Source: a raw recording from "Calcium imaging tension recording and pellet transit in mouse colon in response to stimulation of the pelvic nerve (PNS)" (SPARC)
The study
The authors test how pelvic nerve stimulation affects colonic motility, using calcium imaging, tension recording and pellet transit. The whole colon was excised from adult mice, gently flushed and perfused with oxygenated Krebs-Ringer solution at 35 degrees.

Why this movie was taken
It is one of many recordings of the middle colon, made with GCaMP in nitrergic neurons, cholinergic neurons or interstitial cells of Cajal. Here GCaMP6f is in nitrergic (nNOS) myenteric neurons; grey shows GCaMP, brighter when calcium rises. The file name suggests a male mouse and a 20x objective. The pelvic nerve is stimulated at 20 Hz for 10 s, but the onset is not given. Single widefield view, gamma 0.8, one contrast throughout. There are 479 frames, each the mean of 5 raw frames, so about 0.25 s apart over about 120 s if 0.05 in the file name means seconds per raw frame. Averaging blurs faster events. The scale is uncertain. Movement and bleaching are uncorrected, so tissue shift or focus change can alter brightness. It was not chosen for what it shows and may be uneventful.

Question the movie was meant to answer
Does calcium signal in nitrergic myenteric neurons, or the position of the tissue, change during the recording with pelvic nerve stimulation, and if so when and where?

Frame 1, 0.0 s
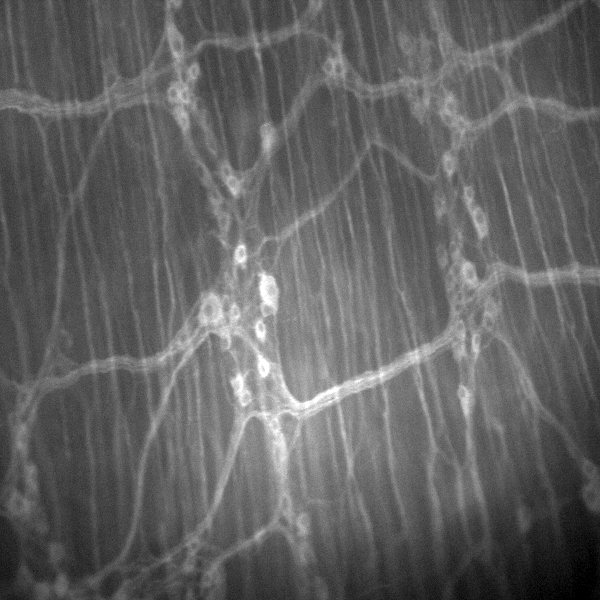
The nitrergic neurons here belong to the myenteric plexus, the nerve network between the colon's two muscle layers. Their cell bodies cluster in ganglia joined by thick internodal strands of bundled axons, while fine, nearly parallel fibres cross the spaces between ganglia, probably motor axons running along the circular muscle. If so, the ganglia are elongated around the gut's circumference, and the long strands linking them run roughly along its length.

Nitrergic neurons are known to include inhibitory motor neurons, whose nitric oxide relaxes muscle partly through interstitial cells of Cajal, and some descending interneurons. Their ongoing activity restrains contraction, and coordinated inhibition and excitation propel content. Pelvic parasympathetic fibres excite enteric neurons, largely through nicotinic synapses, so stimulation could recruit these cells directly or through interneurons, while excited cholinergic motor neurons contract the muscle and move the tissue.

At this moment the network appears intact and in focus through most of the field. Many somata show GCaMP6f as a bright rim around a darker nucleus, as expected for a largely cytoplasmic sensor in healthy cells. The central ganglion and the strand leaving it are brightest, but expression, depth and uneven illumination could explain that as well as higher calcium. One frame cannot reveal firing, so this serves as the reference for later change.

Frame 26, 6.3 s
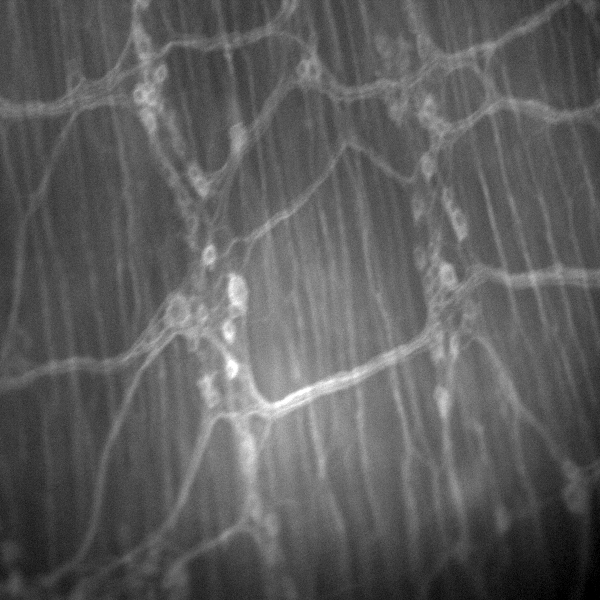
The colon wall is moving, probably because smooth muscle is contracting or releasing nearby, carrying the myenteric plexus with it. The network first drifts toward one end of the gut, then loses focus from about 3 s and is badly blurred by 4–5 s. It then returns to focus while moving further the other way, past its starting position. The blur suggests the wall lifted or sank. The central ganglion ends up displaced more than its neighbour, so the gap between them widens by roughly 5%, a sign of mild stretch along the gut if its long axis runs along the thick strands.

Many central somata now look dimmer, yet the strand is sharp again. A fall in calcium is possible, but slightly different focal depth could do the same. One soma near the strand's origin stays bright while its neighbours fade, a weak candidate for a calcium rise. With stimulus onset unknown, this may be spontaneous motility or the nerve's effect.

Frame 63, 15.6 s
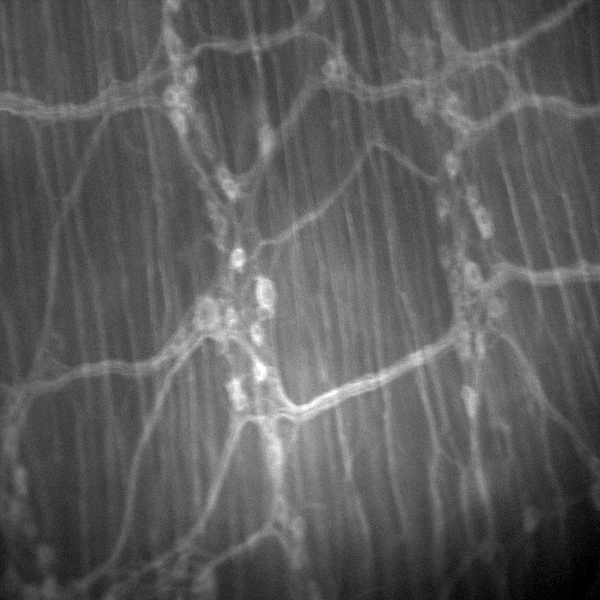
The colon wall keeps shuttling back and forth along what is probably the gut's length, carrying the plexus with it. The ganglia first continue away from the side of their first drift until about 8.2 s, by roughly a third of the bright strand's length. They come partway back by 10 s, slip away again by 12–13 s, then return almost to their starting position by 15.6 s, bringing another ganglion into view at the trailing edge. Neighbouring ganglia travel almost together, and spacing narrows by only a few percent at most, so most of this is probably traction from muscle contracting and relaxing elsewhere rather than strong local shortening. A change of direction every few seconds suggests ongoing motor activity, but cannot separate spontaneous from nerve-evoked contraction.

The small soma near the strand's origin, earlier a candidate for a calcium rise, now looks less convincing: it shows a rim and dark nucleus when fine axons are sharp (7.8 and 12.6 s) and looks filled when they blur, while its brightness relative to its surroundings hardly changes. Several central somata are brighter at 15.6 s, possibly through calcium, but their changed depth and position under uneven light could explain it.

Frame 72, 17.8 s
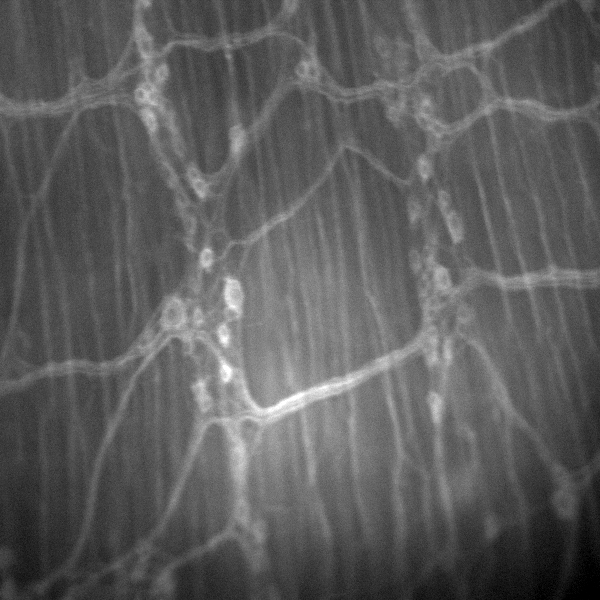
The colon wall reverses again, and this time abruptly. The plexus lingers near its starting position until about 16.6 s and has barely moved by 17.1 s. It then jumps away from the side of its first drift between 17.1 and 17.8 s, covering roughly a fifth of the length of the bright internodal strand. The tissue loses focus during this jump and partly regains it by 17.8 s, so the wall probably also moved in depth.

Neighbouring ganglia shift nearly equally and their spacing hardly changes, so this patch is carried rather than visibly shortening. A brisk contraction elsewhere pulling on it, or recoil as muscle relaxes, would fit equally well; neither can be tied to the nerve.

No nitrergic soma shows a convincing calcium rise. At 16.1–16.6 s the central somata are crisp, with bright rims and dark nuclei, so their brightening at 15.6 s need not mean firing. The uppermost bright soma then dims more than its larger neighbour, but it does so as focus and position change, leaving a calcium fall unproven.

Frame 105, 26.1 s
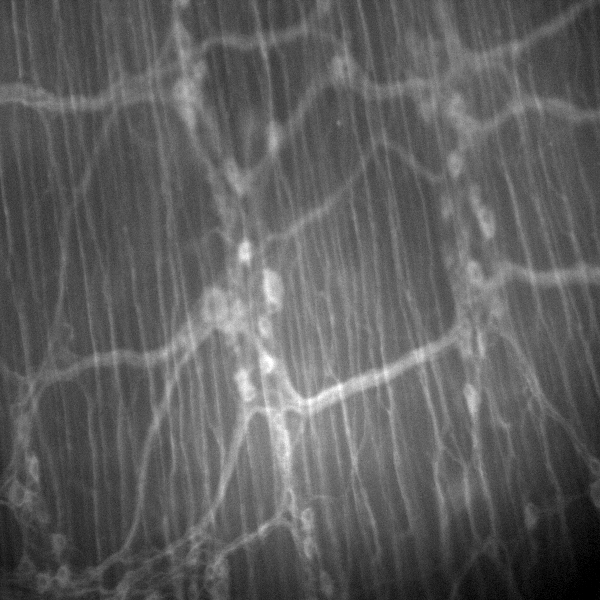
The colon wall now recovers slowly: after settling by about 19 s, the plexus creeps back along the gut, fastest after 24.6 s. By 26.1 s it has moved about a fifth of the bright strand's length, roughly undoing the abrupt jump, and the ganglion at the trailing edge re-enters. Slow relaxation or slow tonic shortening elsewhere could do this. Neighbouring ganglia come about 3% closer, so local shortening is at most slight.

The wall also shifts in depth. Ganglia and axon bundles are crisp at 19.1 s, then central somata blur as many more fine parallel fibres sharpen. The fibres therefore lie at another level, supporting their reading as axons within the circular muscle, and they keep their place over the strand, so the layers travel together. Lower-left somata stay sharp, suggesting a tilted wall.

Central nitrergic somata losing their dark nuclei, and one small soma dimming, fit defocus; no calcium response stands out.

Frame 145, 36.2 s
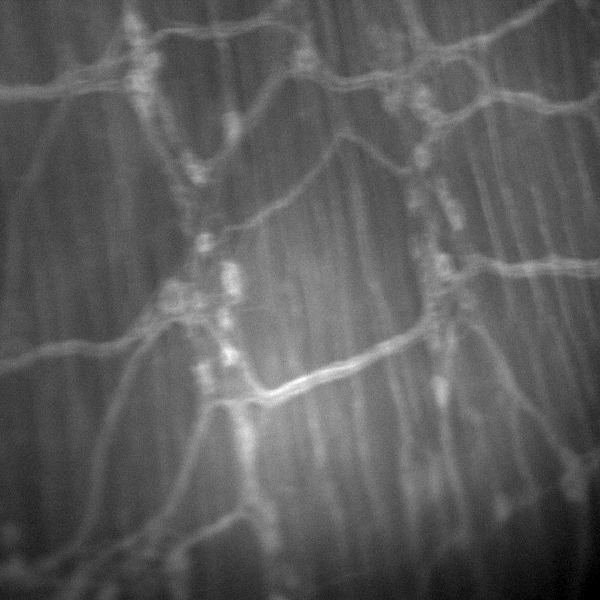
The colon wall finishes its slow return by about 29.4 s, then reverses and carries the plexus away from the side of its first drift, slowing around 31–33 s and moving fastest after 34 s. By 36.2 s it has travelled about a third of the bright strand's length, and the ganglion at the leading edge has left view. Neighbouring ganglia end roughly 4% further apart along the gut than at 26.1 s, reversing the earlier slight closure. Muscle contracting elsewhere may be pulling this patch and mildly stretching it, though local relaxation fits too.

In a published protocol for this preparation, two-minute videos received the same 10 s, 20 Hz pelvic stimulus 30 s in (PMC11937701). If that holds here, the nerve is stimulated from about 30 s, yet until about 36 s movement stays within the earlier range.

The wall also keeps shifting in depth. Somata and axon bundles sharpen by 27.9 s; later the fine fibres blur first, while central somata stay clear until about 32.9 s, which again puts the fibres at a different level.

Central somata regain dark nuclei when sharp, confirming that their filled look at 26.1 s was defocus. No nitrergic soma brightens convincingly against its surroundings, so no rapid calcium response is established.

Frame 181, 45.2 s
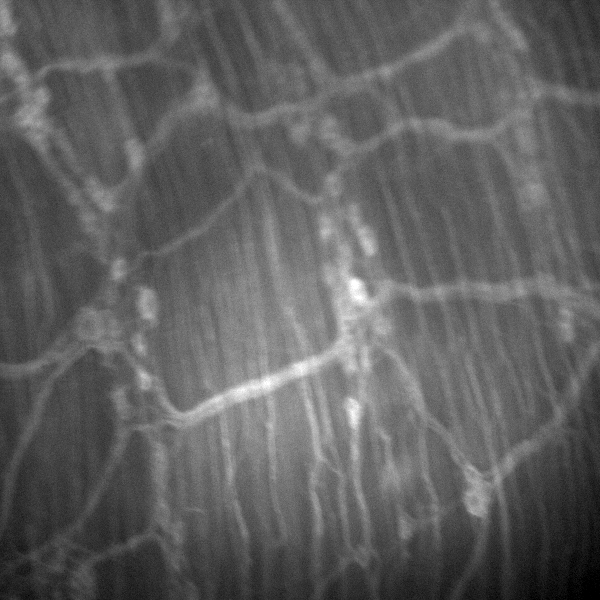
One nitrergic neuron now probably begins a calcium rise. In the ganglion where the bright strand meets another thick strand, one soma stands out from its neighbours from about 42–43 s. It has a bright rim around a dark nucleus at 43.7 s, then looks filled at 45.2 s while nearby somata soften. Its brightness relative to its surroundings climbs from the usual 1.25–1.3 to about 1.4; near the same place at 8–10 s it did not, so uneven light is a poor explanation, and defocus alone should dim it. Synaptic drive probably excited this cell, through pelvic input, a local reflex or spontaneous activity; its ganglion shows no clear collective response yet.

Before this, the colon wall lurches further away from the side of its first drift, by about half the strand's length between 36.2 and 37.7 s. It rebounds most of the way by 40.2 s, then slides back. If stimulation began at 30 s, as in the published protocol (PMC11937701), this lurch falls within the 10 s train and could be an early evoked movement. Ganglion spacing along the gut ends almost unchanged, so muscle elsewhere probably carries this patch.

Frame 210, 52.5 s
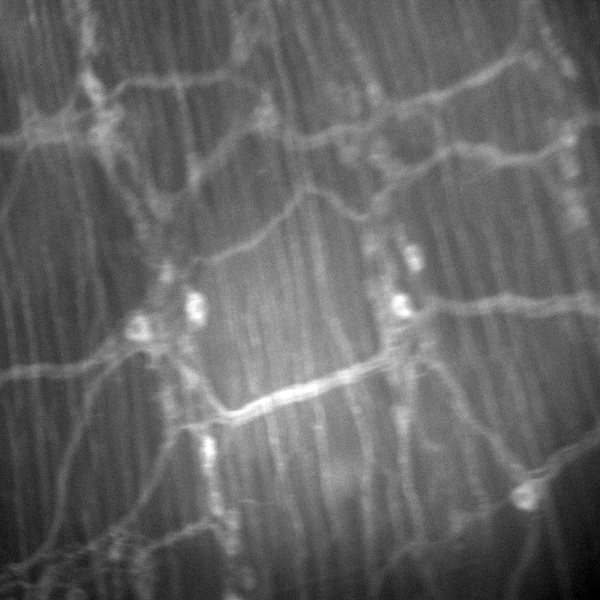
The circular muscle here now probably contracts, and a subset of nitrergic neurons becomes active with it. Between about 45.5 and 50.0 s, spacing around the gut's circumference shrinks by about 15%, drawing further somata into view, while ganglion spacing along the gut barely changes. It partly re-expands by 52.5 s, as in relaxation; tilt or curvature could add to the apparent shortening. The plexus also reverses after 47.7 s and travels nearly half the strand's length.

At least five more nitrergic neurons, in separate ganglia, join the earlier one. An isolated soma and one below the strand's origin brighten by 46.4 s; the two largest somata of the central ganglion and one near the strand's far end follow by about 50.0 s. Against their surroundings they gain roughly 20–45%, staying bright when fibres and rims are sharp at 51.2 s, while other somata beside them stay level or dim slightly. Focus and uneven light cannot pick out single cells this way, so these are selective calcium rises. In spontaneous and evoked contractions of mouse middle colon, about 40% of nitrergic neurons turn on just after the circular-muscle movement begins (PMC11937701), which fits this timing. Pelvic drive or a contraction-linked reflex could excite them; their nitric oxide might then aid relaxation.

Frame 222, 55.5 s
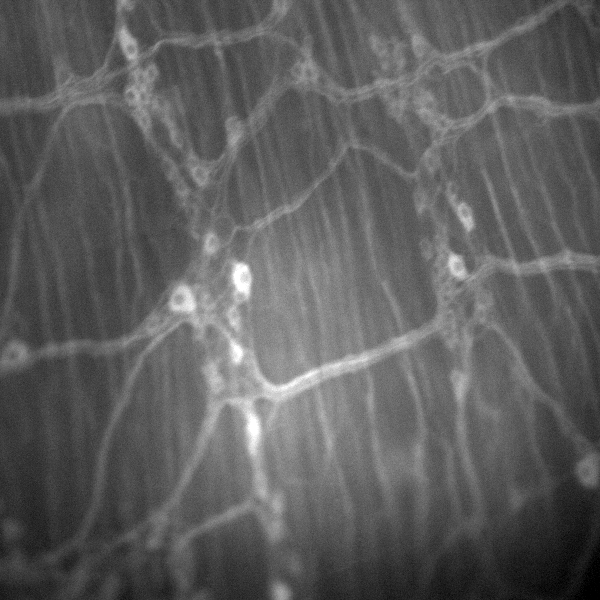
The circular muscle here probably keeps relaxing while the active nitrergic neurons stay bright. By 55.5 s the ganglia are about 5% further apart around the gut's circumference and roughly 3–5% further apart along it, continuing the re-expansion after the earlier shortening; tilt or release of pull from elsewhere could contribute. The plexus also travels about a third of the bright strand's length, obliquely, fastest before about 54 s and then slowing, as if the wall is settling.

The wall crosses the focal plane. Axon bundles, fine fibres and somata are crisp together at 54.0–54.5 s, then the fibres soften while many somata keep clear rims and dark nuclei.

This sharp view is a good test of the calcium rises. With the plexus in nearly the same place and focus as at about 19 s, the large somata of the central ganglion, the one below the strand's origin and two at its far end are still clearly brighter than they were then, so neither fixed expression, blur nor uneven light explains them. The far-end soma that brightened first is still climbing; the central ones have begun to fall. Several neighbours are slightly dimmer than at 19 s, which could mean they have fallen silent, but small focus differences could do this. The isolated soma nears the darker edge, so its decline cannot be judged.

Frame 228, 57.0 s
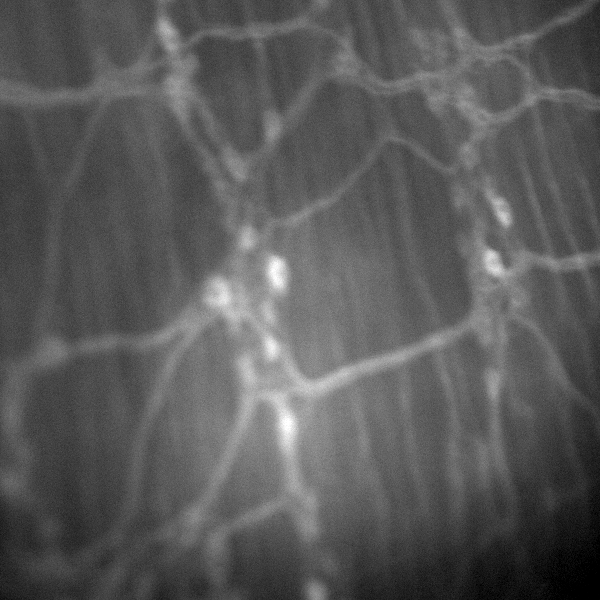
The colon wall picks up speed again rather than settling, as the last note suggested. It carries the plexus about a fifth of the bright strand's length along what is probably the gut's axis, moving slightly faster after 56.2 s. Another ganglion enters at the trailing edge, while the isolated soma leaves view at the leading edge, so its calcium can no longer be followed. The strand keeps its length and spacing around the circumference widens by only about 2%, little beyond measurement error. Local re-expansion has therefore nearly stopped, and muscle contracting or relaxing elsewhere is probably moving this patch.

The wall also tilts or shifts in depth: central somata, the strand and nearby fine fibres all blur, while the ganglion at the strand's far end and fibres beyond it stay clearer. The central nitrergic neurons lose their dark nuclei as this happens, so their filled look is defocus. The brightest somata remain the same ones as before, and none shows a convincing new calcium rise.

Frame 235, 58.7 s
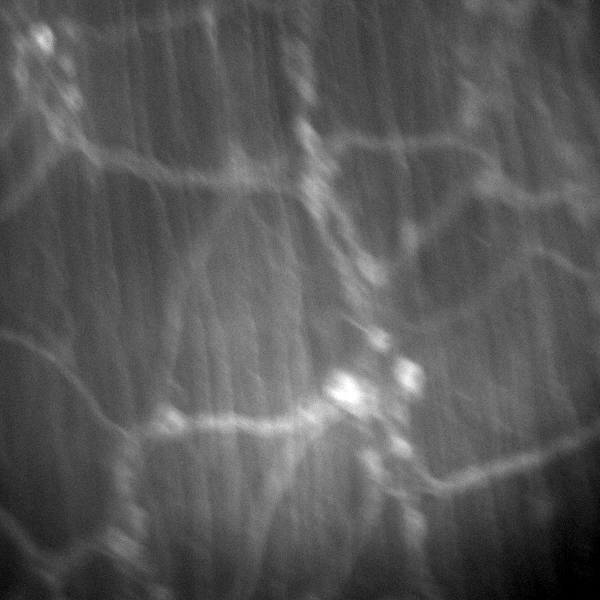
The colon wall suddenly lurches, carrying the plexus obliquely along the gut and, more than in earlier jumps, around its circumference. Until 57.7 s the plexus is already moving briskly toward the strand's far end, by about a fifth of the strand's length, while its somata sharpen. After 57.7 s it jumps, fastest until about 58.5 s, then slows, ending roughly a full strand length away. Spacing within the central ganglionic row barely changes, so this patch is mainly carried. The strands on the trailing side swing by several degrees, however, because their outer ends travel less around the circumference, which suggests uneven pull. Muscle contracting elsewhere probably provides it, though so fast a jump could also be elastic recoil or slip of the tissue. In spontaneous neurogenic contractions of this region, a small first movement is often followed by a larger one in another direction with the main contraction (PMC11937701), which this sequence resembles.

The central nitrergic soma that now outshines its neighbour is one of the large neurons already active before the jump, so it probably still has raised calcium, although residual motion blur makes it look filled and the strand beside it brightens too. Cells carried toward the dark edge fade, which says nothing about their activity. The active neurons at the strand's far end have left view.

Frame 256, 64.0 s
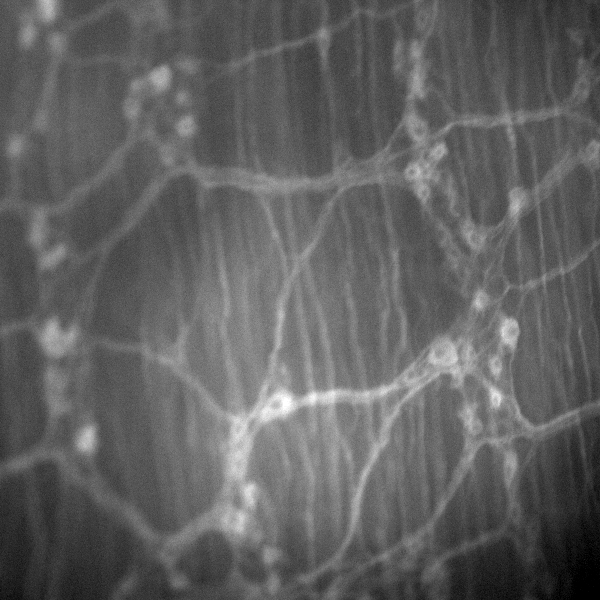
The circular muscle here probably contracts again. From 58.7 to 64.0 s, spacing between ganglionic groups shrinks by about 10% around the gut's circumference, with the left-hand mesh narrowing mainly after 61.3 s, while spacing along the gut hardly changes. Tilt could exaggerate this. Meanwhile the wall carries the plexus along the gut by about three-quarters of the central strand's length, mostly before 60.5 s, bringing another ganglionic row into view. It stalls by 61–62 s, then slips back slightly.

The wall also moves through the focal plane. Everything blurs at 59.7 s; fine fibres sharpen at 61.3–62.3 s while central somata stay blurred, then axon bundles and somata sharpen by 63.3 s. This again places the fibres at another level, as expected for circular-muscle axons.

The large nitrergic soma that outshone its neighbour fades steadily toward its early brightness and shows a rim and dark nucleus again, so its calcium is probably falling, while the other large central soma stays bright. A soma at the next strand junction, newly carried into good light, stands out more from its surroundings than it did at 26–29 s near the dark edge. It may be active too, but the change of light leaves that uncertain.

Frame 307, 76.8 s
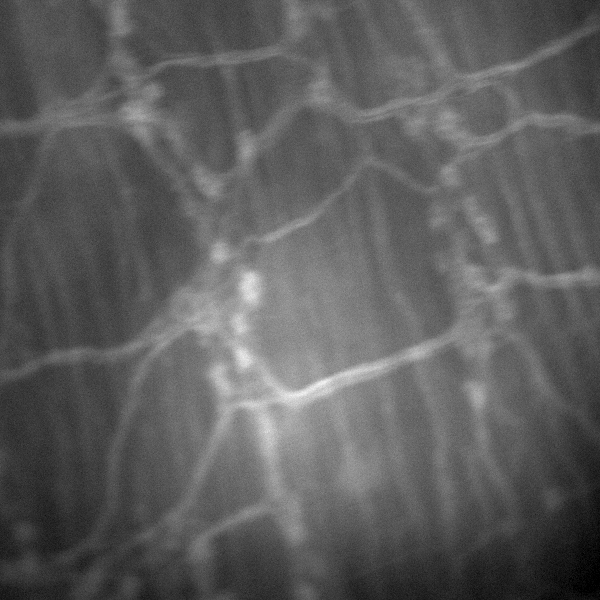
The colon wall now relaxes out of its large excursion, and the nitrergic responses end with it. The plexus first oscillates by about a third of the central strand's length. From about 70 s it then moves one way along the gut, more slowly between 72.6 and 74.8 s, ending nearly one and a half strand lengths away. That almost undoes the displacement of 57–61 s and brings the strand's far end back into view. Spacing around the circumference widens by about 10%, mainly after 74.8 s, as in circular-muscle relaxation, though tilt or passive stretch could contribute. Spacing along the gut stays about 10–13% wider than at the start, so the patch remains stretched lengthwise.

The nitrergic neurons lose their extra brightness at different times. One large central soma is at or below its early level by 67–68 s; the junction soma is only a faint rim by 68.3 s in sharp focus. The other large central soma stays bright until about 70 s, then falls within roughly 2 s, as does the one below the strand's origin. Light and focus change as the tissue moves, but these cells do not brighten again when they return to their old place, so calcium has probably fallen. At 76.8 s the far-end somata are also back near baseline. The filled, blurred central chain there shows no established calcium rise.

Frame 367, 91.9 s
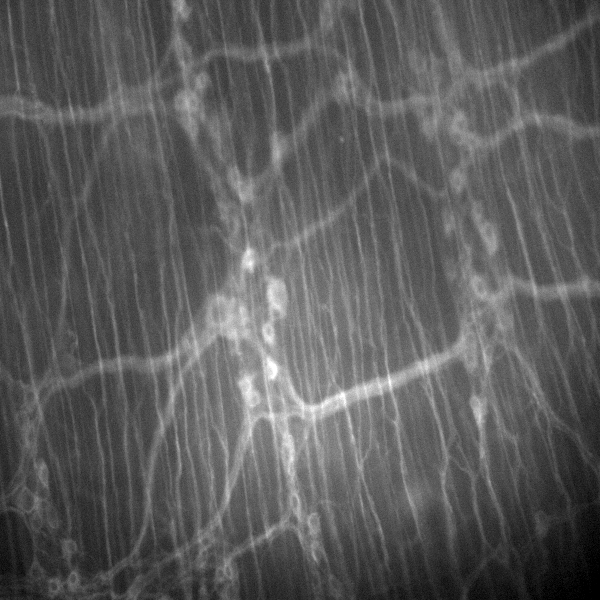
The colon wall now recovers from its lengthwise stretch. Between 76.8 and 91.9 s, spacing between the two main ganglionic rows falls by about 10%, mostly progressively after 81.8 s, which brings it back almost exactly to its value at the start of the recording. Spacing around the circumference rises by about 5%, nearing its starting value too. Release of stretch with continued circular relaxation is therefore the simplest reading; longitudinal muscle contraction could help, and tilt could contribute. The plexus also swings around the circumference and back by 81.8 s. It then drifts along the gut, pauses, and reverses between 86.9 and 89.4 s by about a quarter of the strand's length, then nearly stops as another ganglion enters.

The wall also changes depth: somata and axon bundles sharpen first, then branching fine fibres become crisp over a softened strand, fitting axons within circular muscle.

The central nitrergic chain regains rims and dark nuclei by 84.4 s, so its filled look at 76.8 s was largely defocus. The neurons that were bright at 50–57 s, in the central ganglion and at the strand's far end, now look like their neighbours, as they did in the first half-minute. That return supports a transient calcium rise rather than fixed expression.

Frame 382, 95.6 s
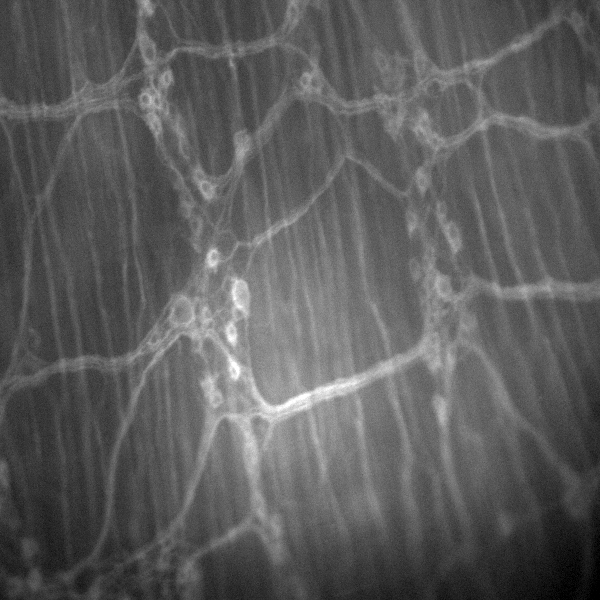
The colon wall starts moving again after its brief pause, carrying the plexus along what is probably the gut's axis by about a fifth of the bright strand's length. It creeps at first, speeds up after about 93 s, and is fastest between 94.9 and 95.6 s, taking the lower ganglion on the leading side partly out of view. Spacing between the main ganglionic rows, and around the circumference, stays essentially unchanged, so this patch keeps the near-starting spacing it has regained. The new force probably comes from muscle contracting or relaxing elsewhere, in a movement no larger than those of the first half-minute.

The wall also shifts in depth: the fine fibres lose focus as the axon bundles and most central and upper somata sharpen, reversing the previous order and again placing the fibres on another level. Lower somata and the strand's far end soften, consistent with a tilted or curved wall.

Many nitrergic neurons regain crisp rims and dark nuclei, and the strand's origin looks brighter, but this follows focus, so there is no convincing calcium rise.

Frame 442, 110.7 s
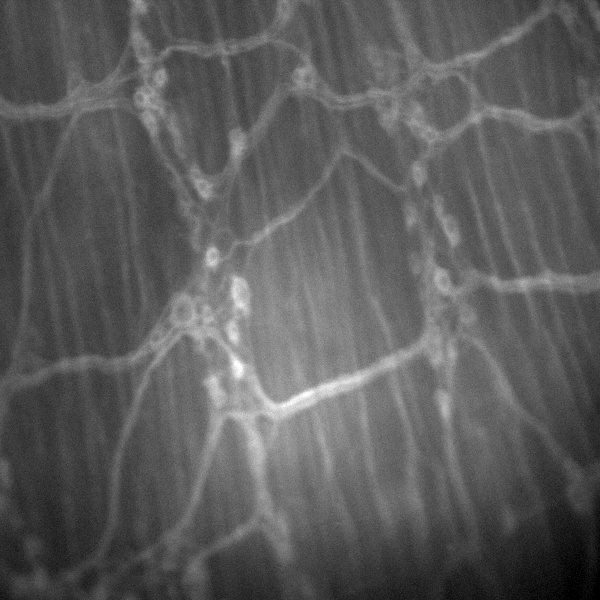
The colon wall goes through one slow out-and-back cycle, probably as muscle elsewhere shortens and then relaxes. The plexus drifts back along the gut by about a sixth of the bright strand's length, hesitating near 100.7–103.2 s. It then returns in roughly 5 s from 105.7 s, ending close to where it began but rotated by 1–2 degrees. Ganglionic spacing changes by only about 3% and ends near its starting value, so this patch is mainly carried.

Depth cycles too, suggesting linked movement. At 100.7 s individual axons in the strand and elongated somata in the ganglion's circumferential extension become clear. By 103.2–105.7 s part of the central ganglion blurs while branching fine fibres, still crossing the strand, are sharpest, as expected of axons at circular-muscle level. Everything softens as the wall returns.

One small nitrergic soma near the strand's origin ends looking filled while the one above it dims. Its brightness relative to its surroundings hardly changes, however, so defocus is the likely cause, and no collective response appears.

